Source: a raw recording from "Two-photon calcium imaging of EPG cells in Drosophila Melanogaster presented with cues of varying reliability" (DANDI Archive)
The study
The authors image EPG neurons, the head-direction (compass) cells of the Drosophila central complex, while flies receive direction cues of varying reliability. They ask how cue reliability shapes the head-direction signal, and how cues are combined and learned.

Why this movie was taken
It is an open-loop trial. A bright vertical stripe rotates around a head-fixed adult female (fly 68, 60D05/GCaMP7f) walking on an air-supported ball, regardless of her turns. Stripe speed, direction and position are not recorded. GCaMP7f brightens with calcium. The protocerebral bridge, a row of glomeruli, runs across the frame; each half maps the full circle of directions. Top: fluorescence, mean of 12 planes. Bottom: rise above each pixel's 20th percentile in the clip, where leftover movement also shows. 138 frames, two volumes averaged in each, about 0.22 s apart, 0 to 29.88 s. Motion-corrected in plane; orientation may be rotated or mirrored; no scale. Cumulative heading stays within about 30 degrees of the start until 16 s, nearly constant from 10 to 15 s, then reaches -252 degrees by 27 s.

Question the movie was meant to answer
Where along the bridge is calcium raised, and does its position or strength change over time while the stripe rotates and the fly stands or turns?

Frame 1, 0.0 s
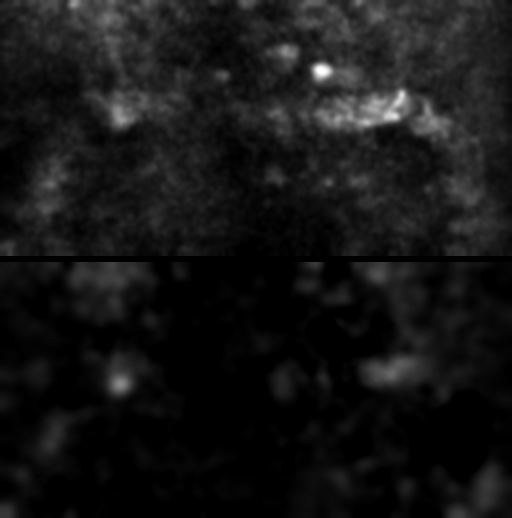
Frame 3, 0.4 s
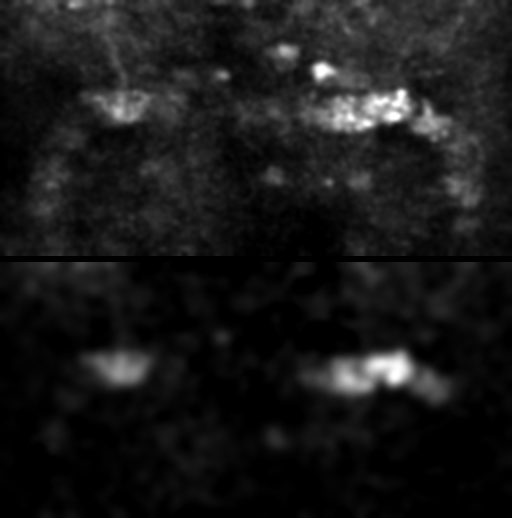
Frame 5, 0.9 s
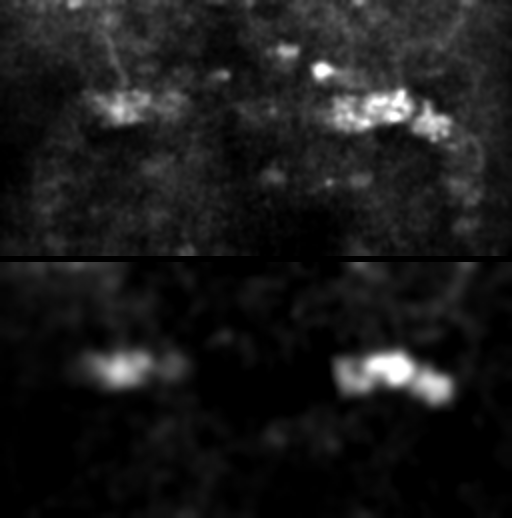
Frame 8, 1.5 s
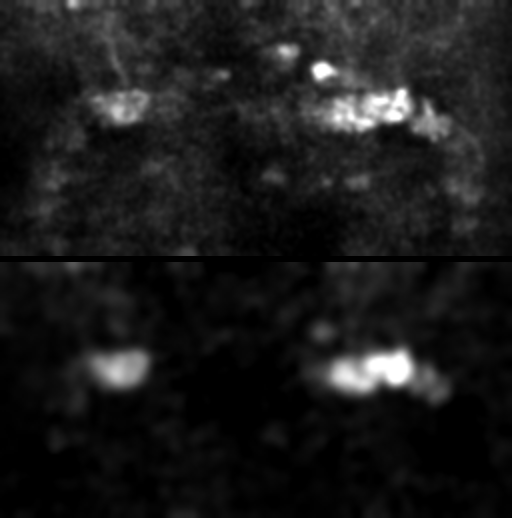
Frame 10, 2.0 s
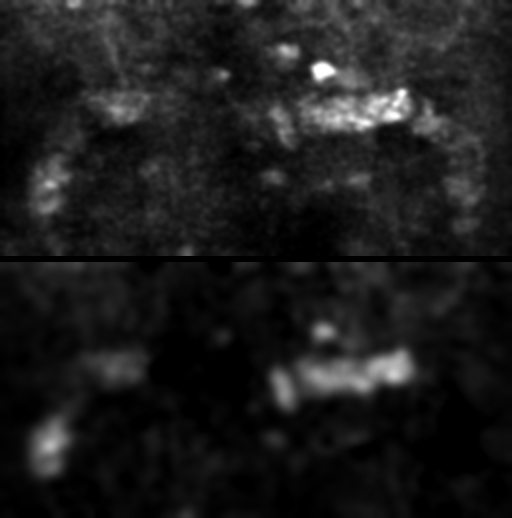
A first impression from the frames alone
The bump shuttles between the same two regions every cycle, but its route around the ring changes one leg at a time. Seen: before about 4 s the bump goes from the lateral-central glomeruli to the midline end through the centre and returns through the centre (0.9, 2.0, 3.3, 4.1 s), with the lateral tip silent. From about 5 s the outward leg still crosses the centre, but the return runs through the lateral tip, giving full circuits. After about 26 s both legs avoid the centre, which is dark at 27.0, 27.3 and 29.0 s, while the same two end regions still alternate (28.1, 29.0, 29.9 s). The rhythm does not break at either switch. Established: the lateral and midline ends of one half are neighbours on the ring, so a passage via the tip is a legitimate path and need not be a jump. Inference: visual drive may fix the timing and two anchor headings, while network state, the stripe-to-compass offset or plasticity decides which way round the bump goes. Net rotations per stripe cycle would then change from 0 to 1 to 0 under constant pacing. The later notes describe the changed region, but not this stepwise swap of routes between shared endpoints.

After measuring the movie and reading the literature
Fly compass alternates between swinging and full circling
While a stripe circled a fly at a steady pace, activity in its compass cells sometimes swung back and forth and sometimes went all the way round the ring, and in 13 of 15 cycles it kept the same one-way sense underneath, but why it swings in some cycles and circles in others is not established.

The stripe circled at a steady rate and the compass bump kept that rhythm throughout, 1.94-1.95 s per cycle or about 185 deg/s, near the 180 deg/s in the source Methods. The first reader saw the bump alternate between two regions by different routes. That core is real. At 0-4 s the centre of the right half is lit at the crossings and the lateral tip silent; at 25-30 s the tip is bright and the centre nearly dark. Both halves agree (0.97), and over 45 decodings the first two and last two cycles always have zero net turns, while cycles starting at 7.8-11.7 s have a full turn in 80-100%.

The stepwise story is not real. Tip-to-tip swings occur at 6-7.6 s and again at 17.5-21 s, and a full turn returns at 21.4 s. The lateral turning point moves from ~180 to ~260 deg. The count of full turns, 6 or 4 of 15, depends on normalisation.

Beneath both patterns lies a one-way component. Its sense holds in 13 of 15 cycles here and 35 of 35 in three other stripe movies, including 23 of 25 net-zero cycles. A pendulum on one path would have no preferred sense. The same fly's other recording has the opposite sense, arguing against scan timing.

The cause of swinging versus circling is untested. I favour, at about 40%, a sum of the one-way component and a slowly shifting standing one, strong near 150 deg early, nearly absent at 8-15 s, mostly near 320-360 deg late. But the standing part comes from the same trajectory, and when it was taken from neighbouring cycles instead, only 9 of 15 cycles were predicted, no better than guessing. A toy sum shows the switch but not the large counter-rotating term. Chance flips of a narrow two-region alternation remain close behind.

Processing matters. Each frame averages two volumes, so ~40 stripe-degrees pass per frame and calcium decay blurs crossings; the route is ambiguous at several. In the toy model, this averaging did not turn a uniform rotation into a swing. The 20th-percentile baseline and normalisation affect the standing part. Averaging 12 planes hides axial shifts; the clip is one 30 s excerpt, and the stripe log is missing.

Swinging and circling both appear in all four decodable stripe movies from two flies, one with disagreeing halves; the exact order in none of the other three. The paper cites such trials in Extended Data Fig. 7, which I could not see. This is a descriptive case of known cue conflict, not evidence of stepwise route choice or plasticity.

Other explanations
1. A narrow, nearly two-region alternation with a weak one-way bias, where low-amplitude crossings make net turns flip by chance: ~30%. For: counter-rotating term 0.5-0.9 of main; first component 50% of variance; low vector length at crossings; held-out prediction failed. Against: several cycles of each type agree in 100% of decodings, and centre vs tip brightness differs without any decoder. 
2. Genuine switching of one bump's path by network state or plasticity (first reader): ~20%. For: routes differ decoder-free. Against: order not stepwise, endpoints move. The plasticity form is disfavoured, since changes revert in seconds (21-25 s) and the paper reports restabilisation over minutes. No manipulation to test it. 
3. Axial movement or bleaching: ~6%. Against: centre darkens in phase with the stripe, returns to 89-104% at 22.2-22.9 s, both halves agree. It could contribute to the tip's baseline rise after 4 s. 
4. Stripe reversal: ~4%. Against: stable sense and period; record says rotating, Methods list constant speeds. The stripe log is absent.

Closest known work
Nearest, PMC12321575 (opened): same dataset and stimulus; visual versus self-motion conflict, bump follows one or the other. What is left as new is only descriptive: per-cycle alternation of swinging and circling under one pacing, with the one-way sense preserved. 
PMC9729112 (opened, passages): EPG neurons under a continuously rotating open-loop bar, per-cycle preferred position and amplitude; ~18 deg/s, about tuning plasticity, not path round the ring. 
PMC11365315 (opened, passages): ring-attractor model, averaging for small and winner-take-all for large conflicts; simulation only. 
PMC5440168 (opened, passages): self-motion integration, notes cue jumps can reset the bump; no rotating open loop found. 
PMC12724720 (opened, passages): plasticity, closed loop and dark. 
PMC10060160, PMC13450861 (not opened, listing only). PMC4704792 could not be opened.

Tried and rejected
Held-out prediction of turns per cycle: failed here and in 15982116, inconsistent in 15982052 and 15982049. 
Correction to my first draft: the own-cycle fit mispredicts three of 15 cycles here (3.9 and 23.3 s predicted full but net 0; 15.6 s predicted 0 but full), not four. 
Walking state: full-turn cycles have slower turning here (median 1.2 vs 14.7 deg/s, p=0.08), but not in 15982116 (10 vs 7); standing/rotating ratio vs turning rho=0.17 (p=0.55) here, -0.52 (p=0.06) in 15982116. 
Standing part following the -252 deg heading change: no simple match. 
Plain unwrapped turn count: halves diverge by whole turns at low-amplitude crossings. 
15982087: too dim.

